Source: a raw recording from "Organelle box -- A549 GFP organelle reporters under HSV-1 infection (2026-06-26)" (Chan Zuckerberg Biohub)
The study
Live A549 human lung adenocarcinoma cells, each well carrying one GFP-tagged organelle marker, are filmed uninfected or with mCherry-tagged herpes simplex virus 1 (HSV-1) at MOI 3, on a spinning-disk confocal.

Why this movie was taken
It is one of 32 infected fields (wells B5, C5) with this marker; 9 uninfected fields (well A5) are the control. Nobody chose it for what it shows. This field is from infected well B5. Top left: GFP-tagged G3BP1, a marker for stress granules, as a maximum projection that may not span the cells' whole depth. Top right: label-free phase, one plane. Bottom left: viral mCherry, which reports infected cells, one plane. Bottom right: Hoechst (DNA), one plane. There are 7 frames, 3 h apart, from 0 to 18 h after virus was added; 0.352 µm per pixel. Cells can move, divide or detach unseen between frames. Fluorescence is reduced in size and shown at gamma 0.7 with fixed contrast; the brightest parts can saturate. Bleaching, drift and focus are not corrected. Fields of one well may overlap and are not independent replicates.

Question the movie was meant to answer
Do the G3BP1 signal, cell shape, nuclei and viral mCherry change over 18 h after virus is added, and if so when and in which cells?

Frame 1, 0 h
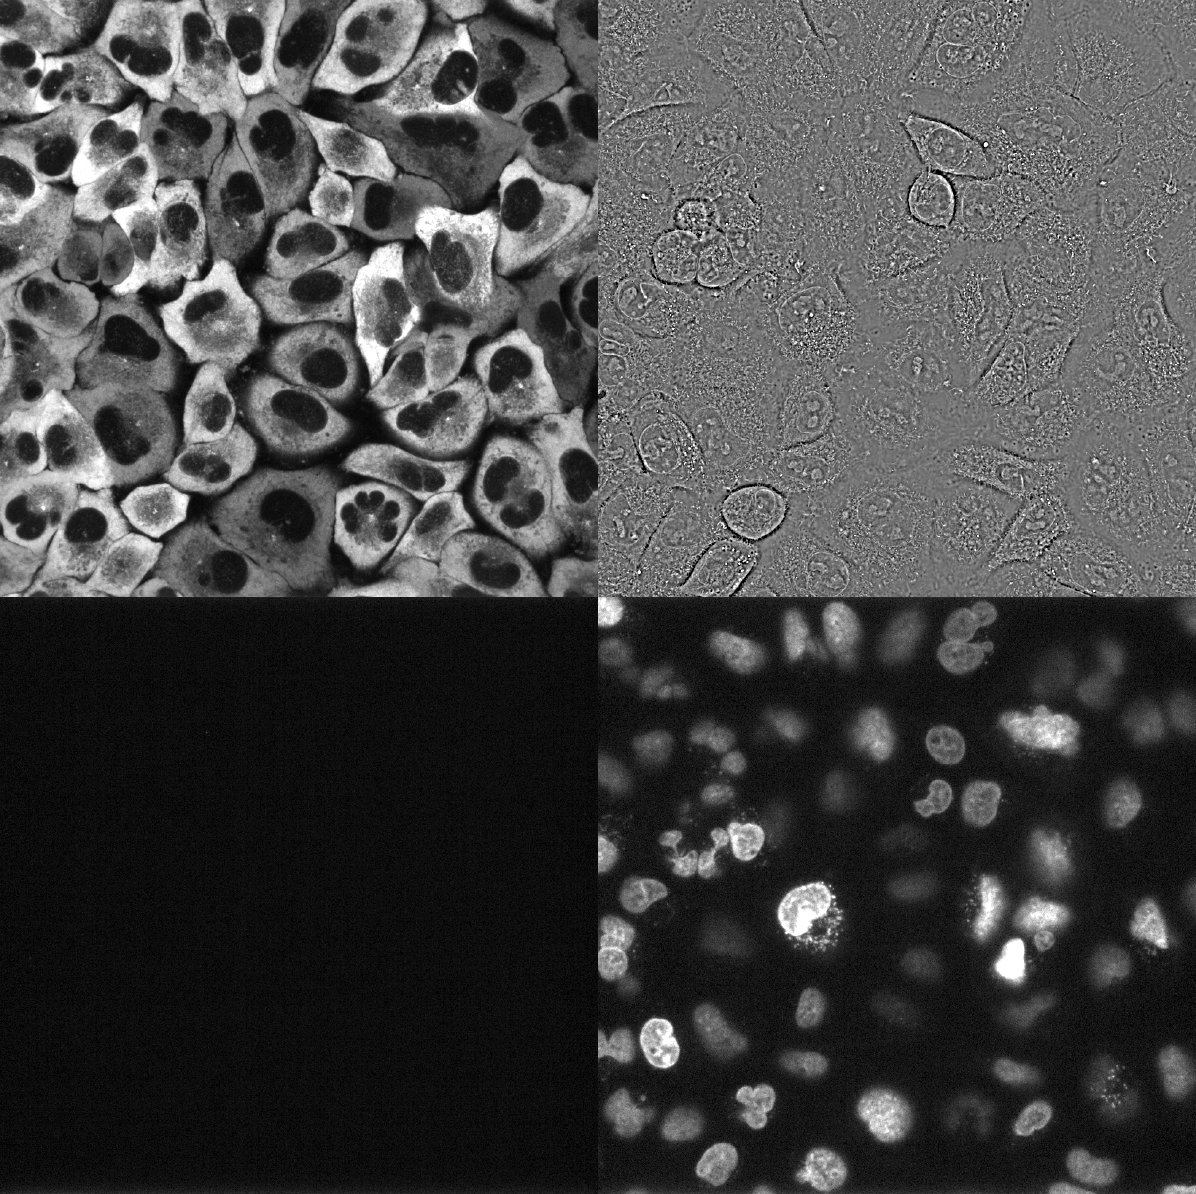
These A549 lung epithelial cells form a nearly confluent, mostly flat sheet, and their G3BP1 is in its resting state. G3BP1 is an RNA-binding protein that stays dispersed while ribosomes occupy mRNA. When stress kinases such as PKR phosphorylate eIF2α and initiation stalls, G3BP1 binds the exposed mRNA and condenses with it into stress granules. Here it fills the cytoplasm smoothly and is largely excluded from nuclei. The few small specks beside some nuclei are too sparse to indicate a general stress response, and the cell-to-cell brightness differences probably reflect tag expression.

The experiment asks whether HSV-1 disturbs this state. The virus replicates in the nucleus and makes double-stranded RNA that can activate PKR, but in other work its ICP34.5, Us11 and vhs proteins restrain this pathway, so granules may never appear. At MOI 3, about 95% of cells should receive infectious virus if delivery is random.

No cell shows viral mCherry yet, as expected before viral gene expression. Many nuclei are already lobed or fragmented, including one flower-shaped nucleus, a few cells are rounded, and some have very bright Hoechst or DNA-stained specks around the nucleus. These abnormalities precede detectable infection, so later ones cannot automatically be blamed on the virus.

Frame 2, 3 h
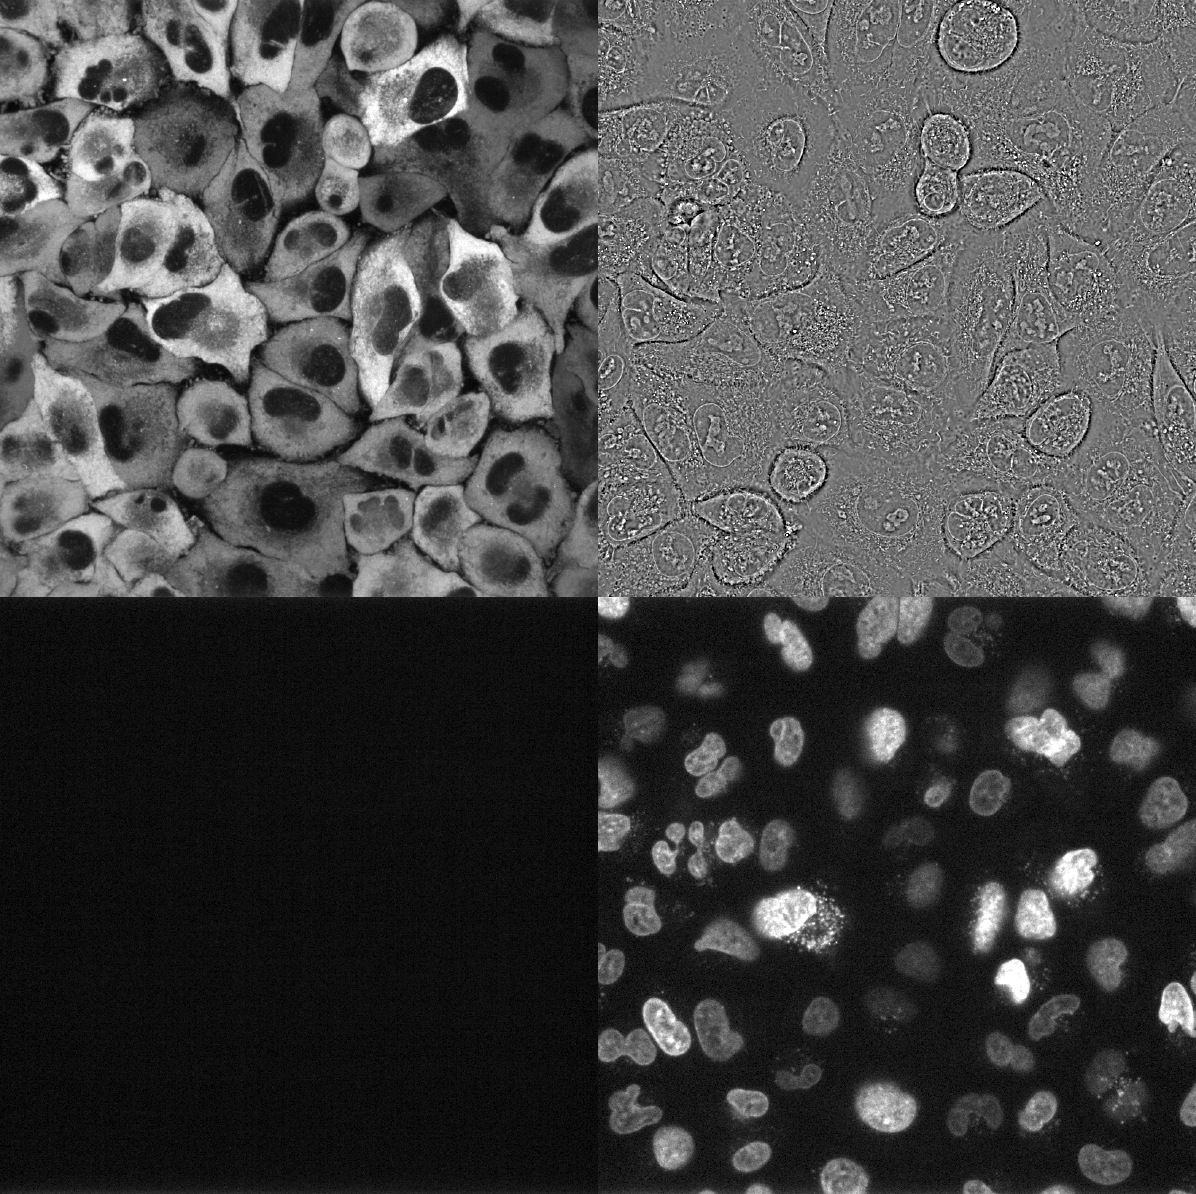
The cells' translation machinery shows no sign of a general stress response at 3 h: G3BP1 still fills the cytoplasm smoothly, with only the sparse specks seen earlier. No cell has detectable viral mCherry. HSV-1 can enter and start immediate-early transcription within this time, so infection may be under way before enough fluorescent protein has accumulated and matured. The reporter cannot yet tell infected from uninfected cells.

The main change is in cell shape. The epithelial cells crawl and rearrange, narrowing several gaps. A few round up, including a large cell that was flat at 0 h and the angular member of a touching pair. The large cell keeps its lobed interphase nucleus, so this is not mitotic rounding. Virus, handling stress or loosened adhesion could each be responsible.

Some nuclei look less dark in G3BP1, including the flower-shaped one. Cytoplasm over the nucleus in thicker cells could explain this in a projection, so it is not evidence of nuclear entry.

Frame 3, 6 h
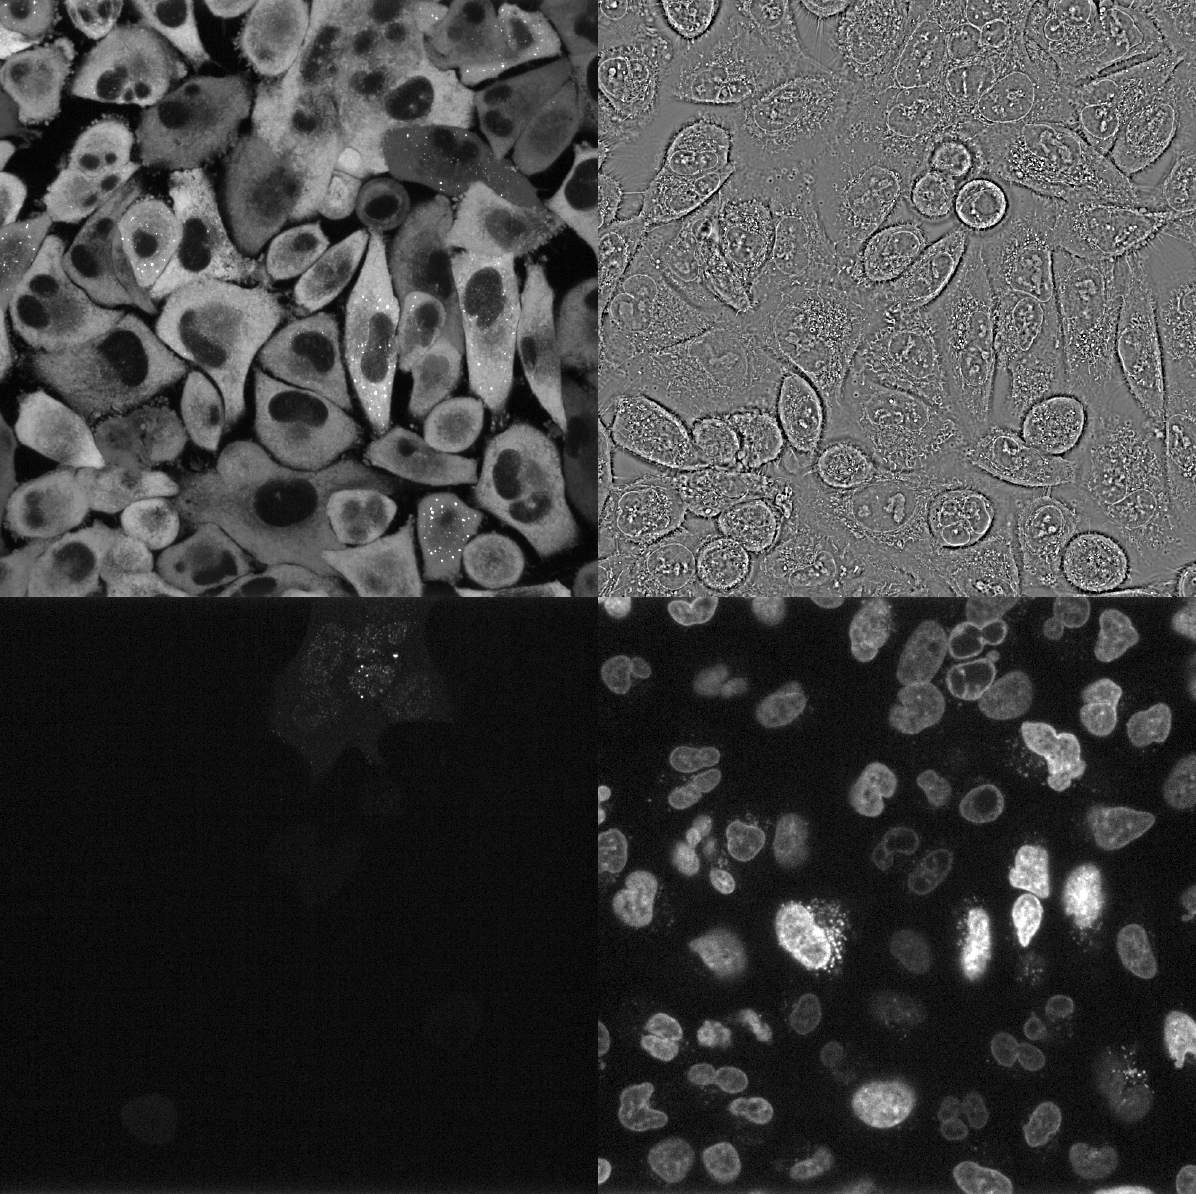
The virus has now taken over some nuclei. A broad cell with at least six nuclei makes mCherry, with spots over its nuclei and a faint signal throughout its cytoplasm. Several separate cells of unequal G3BP1 brightness lay here at 3 h, so they have probably fused through viral glycoproteins. Its two nuclei with chromatin pushed to the rim, as when HSV-1 replication compartments expand (PMC5378911), lie about where the large cell had rounded up, so that cell may have led the infection here. A few smaller, rounded or tapered cells also have mCherry just above background, some with similarly hollowed nuclei, so the reporter undercounts infection.

G3BP1 condenses into bright cytoplasmic granules in several other cells, indicating a stress-granule response. These cells lack clear mCherry, while the fused cell shows no comparable granules. The virus may suppress PKR signalling where its genes are strongly expressed, with granules marking early or abortive infection or bystander stress. Several granule-bearing cells have bright Hoechst, but two uninfected fields imaged the same way, which also hold bright-Hoechst cells, show no such granule-filled cells, so dye and light alone are an unlikely cause.

Elsewhere, cells retract, taper or round up, opening gaps consistent with weakened adhesion.

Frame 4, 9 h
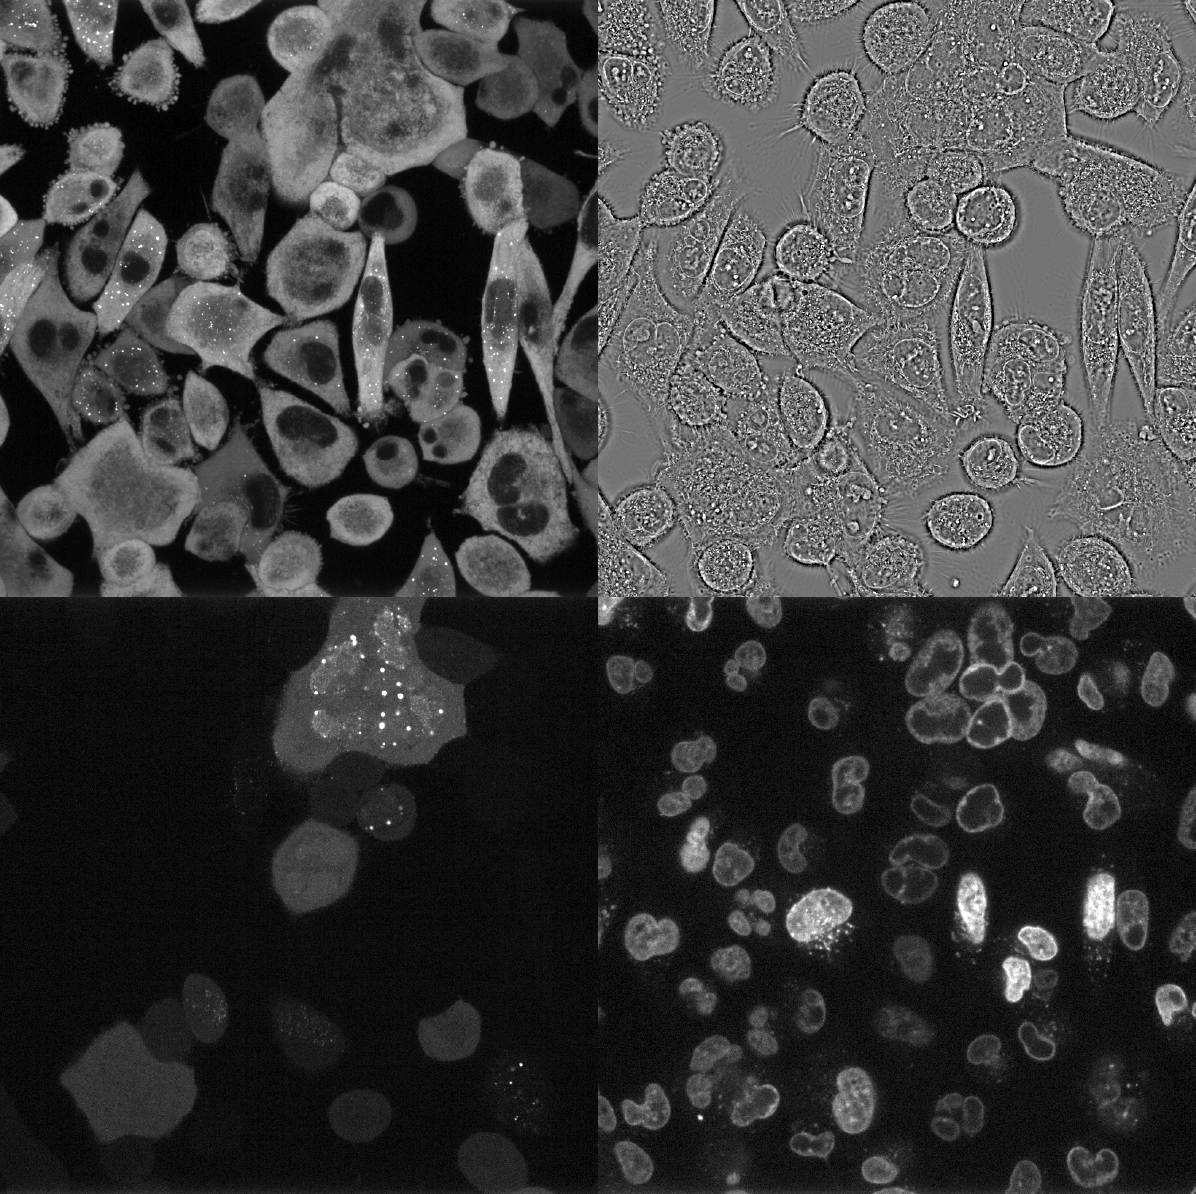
Infection is spreading into visibility, and stress granules still mostly avoid the cells that express it. The fused cell makes more mCherry, now with large bright spots. Its nuclei were already grouped at 6 h; several now have chromatin pressed to the rim, and they abut one another, so swelling and crowding may explain the tighter packing as well as active gathering. A broad star-shaped cell and a hexagonal one with two hollowed nuclei now make diffuse mCherry, as do several rounded cells. The star-shaped cell lies where one weakly expressing rounded cell and several others were separate at 6 h, so it probably also arose by fusion.

These clear expressers keep G3BP1 largely diffuse, whereas granules persist in spindle cells and appear in more mCherry-negative cells. This fits viral restraint of eIF2α phosphorylation, though it is only a correlation. One tapered, granule-filled cell at the field's edge already has a rim-chromatin nucleus with mCherry barely above background, so granules can accompany early infection. G3BP1 contrast over nuclei fades in several expressers, but overlying cytoplasm could cause this.

The sheet is coming apart as cells retract, round up and bleb, with cell-free area doubling since 6 h to about 31%. The change includes mCherry-negative cells that may be infected early or stressed.

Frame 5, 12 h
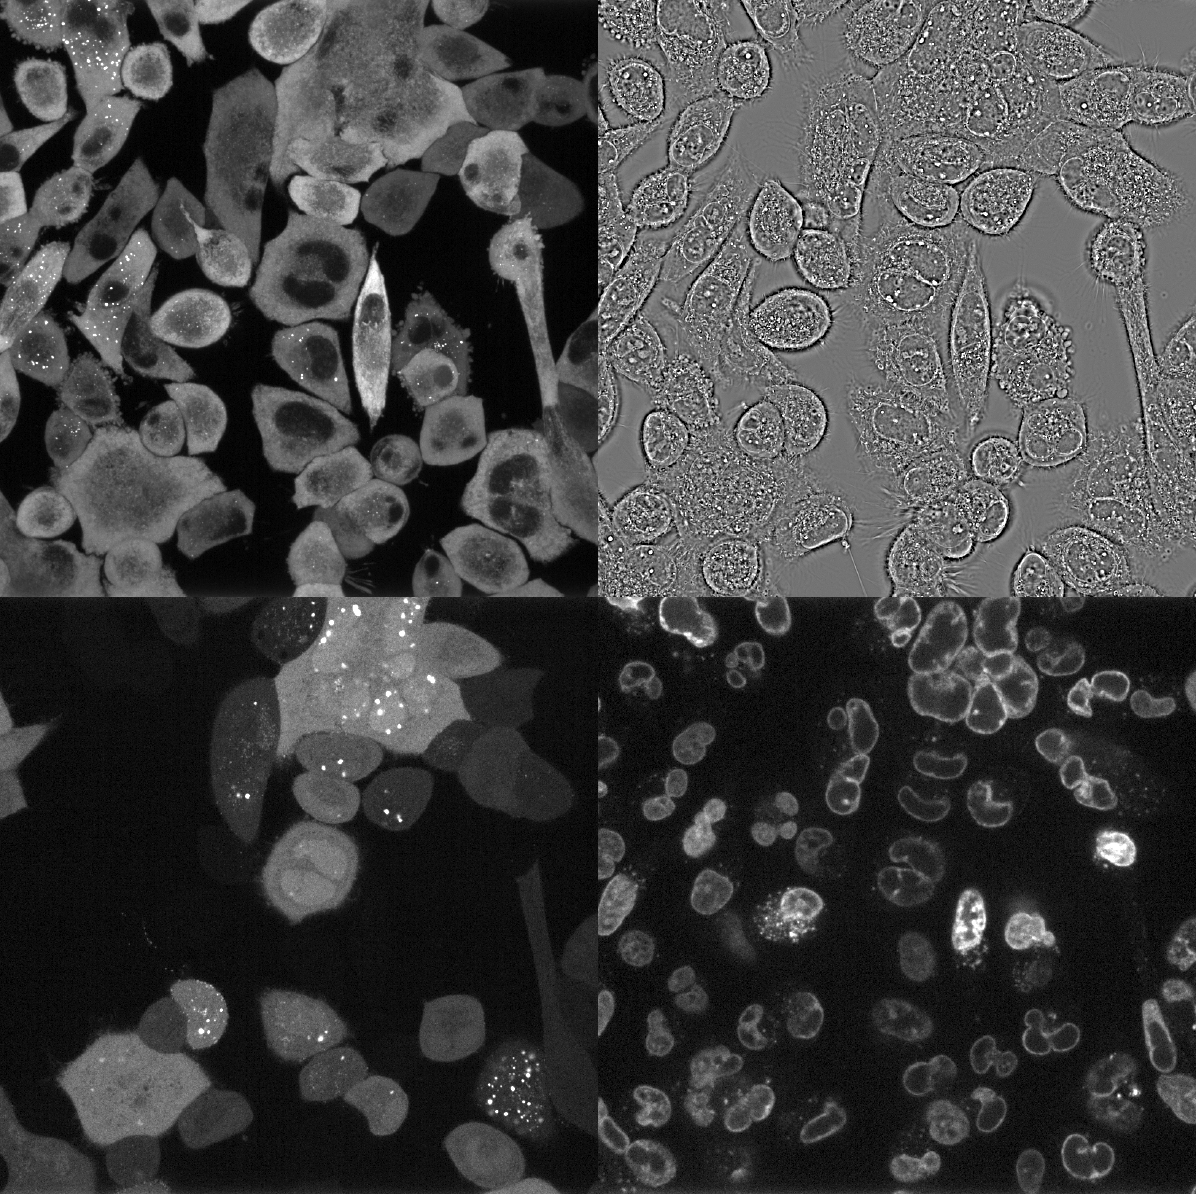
More cells cross into visible viral gene expression, while the fused, star-shaped and hexagonal cells make more mCherry. Many newly positive cells border the fused cell, which could reflect local spread or simply later expression from the original inoculum. Many nuclei now have rim or crescent chromatin, consistent with expanding replication compartments.

G3BP1 stays mostly diffuse in strong expressers. Two neighbours show the contrast: the mCherry-positive cell is smooth, while the mCherry-negative triangular cell above it has gained granules. But most granules also clear from three bright-Hoechst cells without clear mCherry: the central spindle cell, a second spindle cell that rounds up, and a broad cell that rounds up. The central spindle cell's chromatin, unbroken at 9 h, now has dark voids, so viral replication may already be under way. This favours early viral suppression below reporter detection, though ordinary stress recovery is possible. The link is not strict: the edge cell with rim chromatin is still full of granules, and one mCherry-positive cell in the lower central cluster gains a few specks.

The hexagonal cell's nuclei are again sharply dark in G3BP1, so its faded contrast at 9 h probably reflected overlying cytoplasm.

One granule-bearing, mCherry-negative cell blebs heavily where a smoother cell overlaps it. Compact, bright chromatin lies at the overlap, so its owner is unclear and blebbing alone does not show death.

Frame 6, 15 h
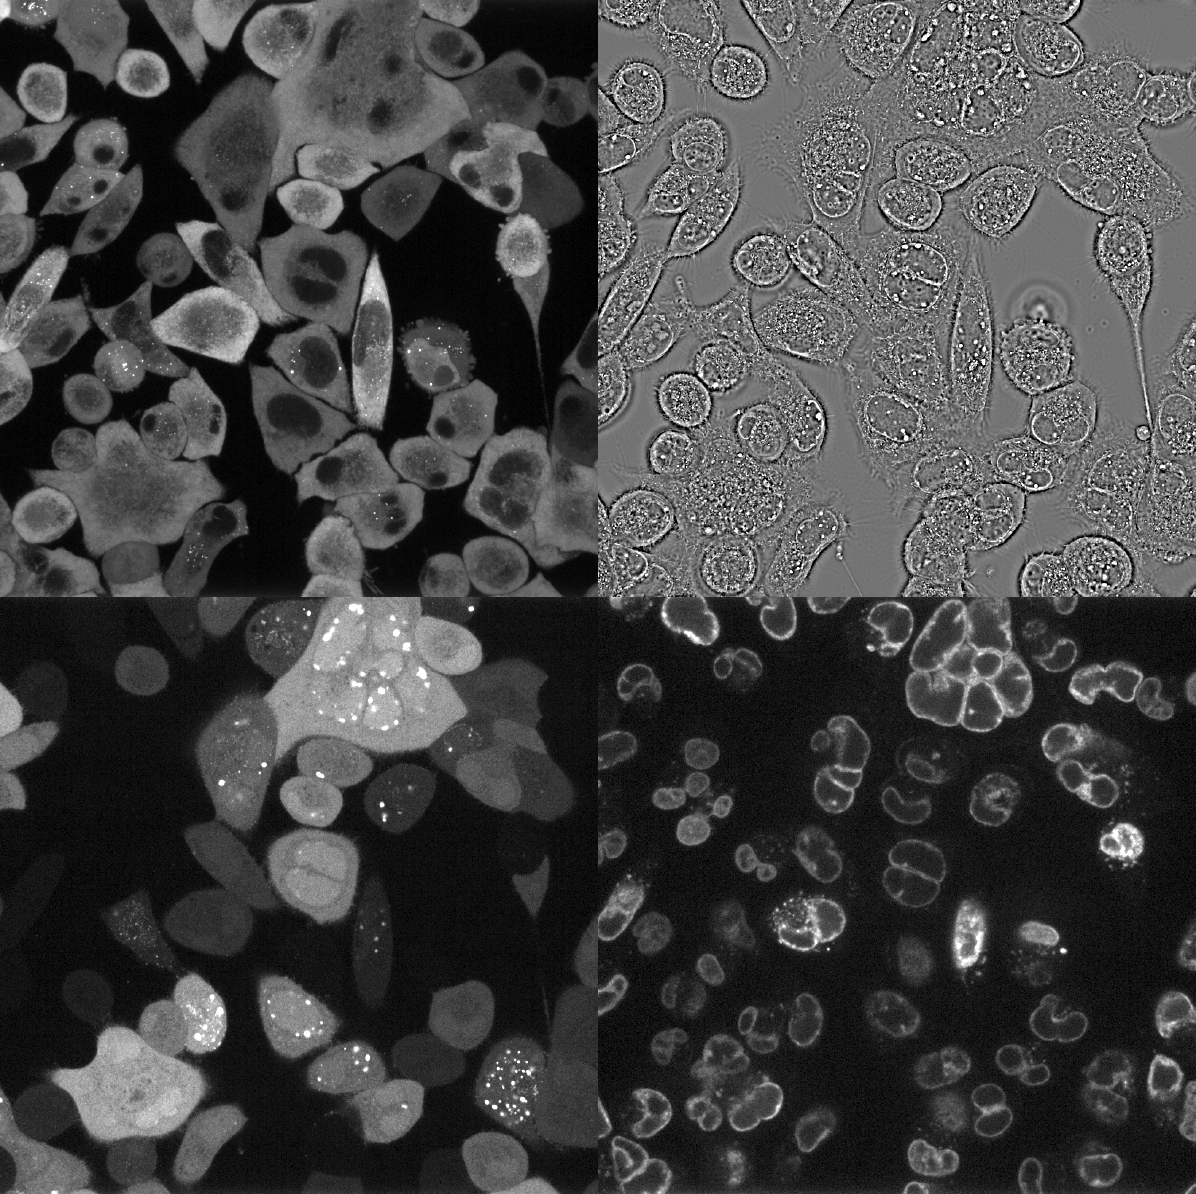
Viral gene expression reaches more cells and intensifies in those already expressing, with mCherry strengthening in the fused, star-shaped and hexagonal cells. The fused cell's crowded nuclei and the hexagonal cell's paired nuclei have Hoechst-stained rims around dim interiors, consistent with replication compartments displacing host chromatin.

The three bright-Hoechst cells whose granules had largely cleared by 12 h now show mCherry, faint in the central spindle and broad cells and barely detectable in the rounded one, and the broad cell's nucleus has split into hollow, rimmed compartments. That order favours early viral suppression below reporter detection, although stress recovery remains possible. The edge cell with rim chromatin also loses most granules, while its mCherry stays barely detectable. The broad cell has spread again, so its rounding was reversible.

Suppression is not absolute. An mCherry-positive cell below the star-shaped cell, smooth at 12 h, now forms G3BP1 granules, and the one in the lower central cluster keeps its specks. Viral restraint of PKR–eIF2α signalling may be incomplete there, or another route may act, such as the STING–PERK pathway linked to G3BP1 granules in other work (PMC13431489).

Adhesion continues to change unevenly. An mCherry-positive cell's long process thins to a thread, leaving a swollen end beneath the rounded bright-Hoechst cell, which is a separate cell. The blebbing cell rounds up and keeps granules, still overlapped by its smoother neighbour.

